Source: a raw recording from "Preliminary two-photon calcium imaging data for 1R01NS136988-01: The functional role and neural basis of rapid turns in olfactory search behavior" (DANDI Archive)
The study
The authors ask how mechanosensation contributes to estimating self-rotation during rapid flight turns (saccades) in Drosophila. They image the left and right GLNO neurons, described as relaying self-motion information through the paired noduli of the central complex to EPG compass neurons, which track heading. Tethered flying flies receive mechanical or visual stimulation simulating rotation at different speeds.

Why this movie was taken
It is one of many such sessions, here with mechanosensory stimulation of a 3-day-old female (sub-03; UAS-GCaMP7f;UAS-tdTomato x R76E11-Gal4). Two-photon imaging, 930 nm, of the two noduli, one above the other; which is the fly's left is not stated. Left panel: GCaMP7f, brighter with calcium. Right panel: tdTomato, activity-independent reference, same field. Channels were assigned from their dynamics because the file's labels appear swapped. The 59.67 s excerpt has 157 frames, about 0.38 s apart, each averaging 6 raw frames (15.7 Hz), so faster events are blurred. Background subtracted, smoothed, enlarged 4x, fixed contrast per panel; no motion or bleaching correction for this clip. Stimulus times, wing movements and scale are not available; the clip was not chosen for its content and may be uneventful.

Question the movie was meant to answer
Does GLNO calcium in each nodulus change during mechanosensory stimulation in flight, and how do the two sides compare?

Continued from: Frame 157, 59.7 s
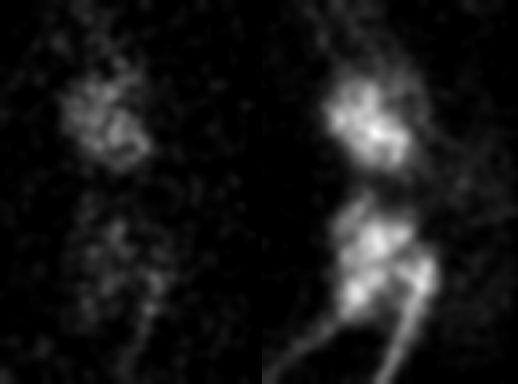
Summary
GLNO neurons are described as carrying self-rotation signals into the noduli, where left–right differences could, through PEN neurons, shift the EPG heading estimate. Here the two GLNO terminal fields start with modest, similar calcium (0.0 s), then mostly alternate (correlation about −0.7). The upper side dominates, for example, at 2.3–3.4, 9.9–11.5, 18.7–21.4, 29.1–31.4 and 42.8–45.9 s; the lower side does so at 4.2–5.7, 14.2–15.7, 22.2–24.9, 32.5–35.2 and 37.1–42.5 s. Dominance lasts from under one second to about five, with no steady rhythm. Surges often load the terminals within one 0.4 s sample, and plateaus that sag and rebuild (34.0, 40.2–42.1, 52.4 s) suggest continuing, fluctuating spiking. Many handovers are graded or overlap (6.5, 12.6, 35.6, 36.7, 48.2, 57.0 s), while others pass through near-quiet on both sides (16.8–17.6, 25.6–26.0, 54.7–55.8 s). Opposite-signed inputs, probably each including its own excitation, fit this best, perhaps sharpened by inhibition. The clip ends with the upper side fading and the lower at its floor (59.7 s).

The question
Partly answered. GLNO calcium clearly changes in both noduli during this session, about fivefold, and the sides compare mainly as opposites: upper high and lower low at 9.9 and 42.8 s, the reverse at 22.2 s. tdTomato varies by only about a seventh either way, largely in the pattern expected from GCaMP bleed-through, with some slight motion (for example 26.8, 36.0, 44.0 and 57.0 s), so these may exaggerate some swings but cannot produce them. The opposition is not strict, because both sides are low together at 17.2 and 55.1 s and share calcium at 12.6 and 48.2 s. Whether mechanosensory stimulation causes the changes is not answered: without stimulus times or wing records, self-generated turn attempts fit equally well. Similar irregular alternation appears in a session from another fly during visual motion, so it is not specific to mechanosensory sessions, and one further mechanosensory fly shows much weaker opposition. PEN calcium flip-flops between the noduli during turns in walking flies (PMC5440168), so alternation can accompany the fly's own turning. Speed tuning and left–right identity also remain unknown.

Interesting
1. Fading of one side often fails to release the other: after shared lulls the lower side reloads (18.0, 56.2 s) without an upper phase, and the upper side stays silent for over a second. Each side probably needs its own excitation; moderately sure, since short events within one 0.4 s sample may be missed. Test: silence one side's GLNO neurons optogenetically while imaging the other.

2. The lower GCaMP-bright branch lags its terminals, by up to about 0.4 s when loading (32.5, 50.5 s) and about 0.2 to 1 s when clearing (26.0, 36.0, 42.8 s). Fibres above the upper nodulus follow their terminals with a similar delay. Thicker neurites may load and clear calcium slowly. Moderately sure; the loading lag is small at several surges and absent at 36.7 s. Test: faster imaging of branch and terminals, with a voltage indicator to compare spiking.

3. The other lower branch carries clear tdTomato but little GCaMP throughout. On average it is slightly brighter when the lower terminals are active, so it may hold some of the same neurites, though motion or stray signal could contribute. It could belong partly to another cell type in the driver line, express less GCaMP or have low calcium. Low confidence. Test: label single cells, trace the branch and stain for GCaMP.

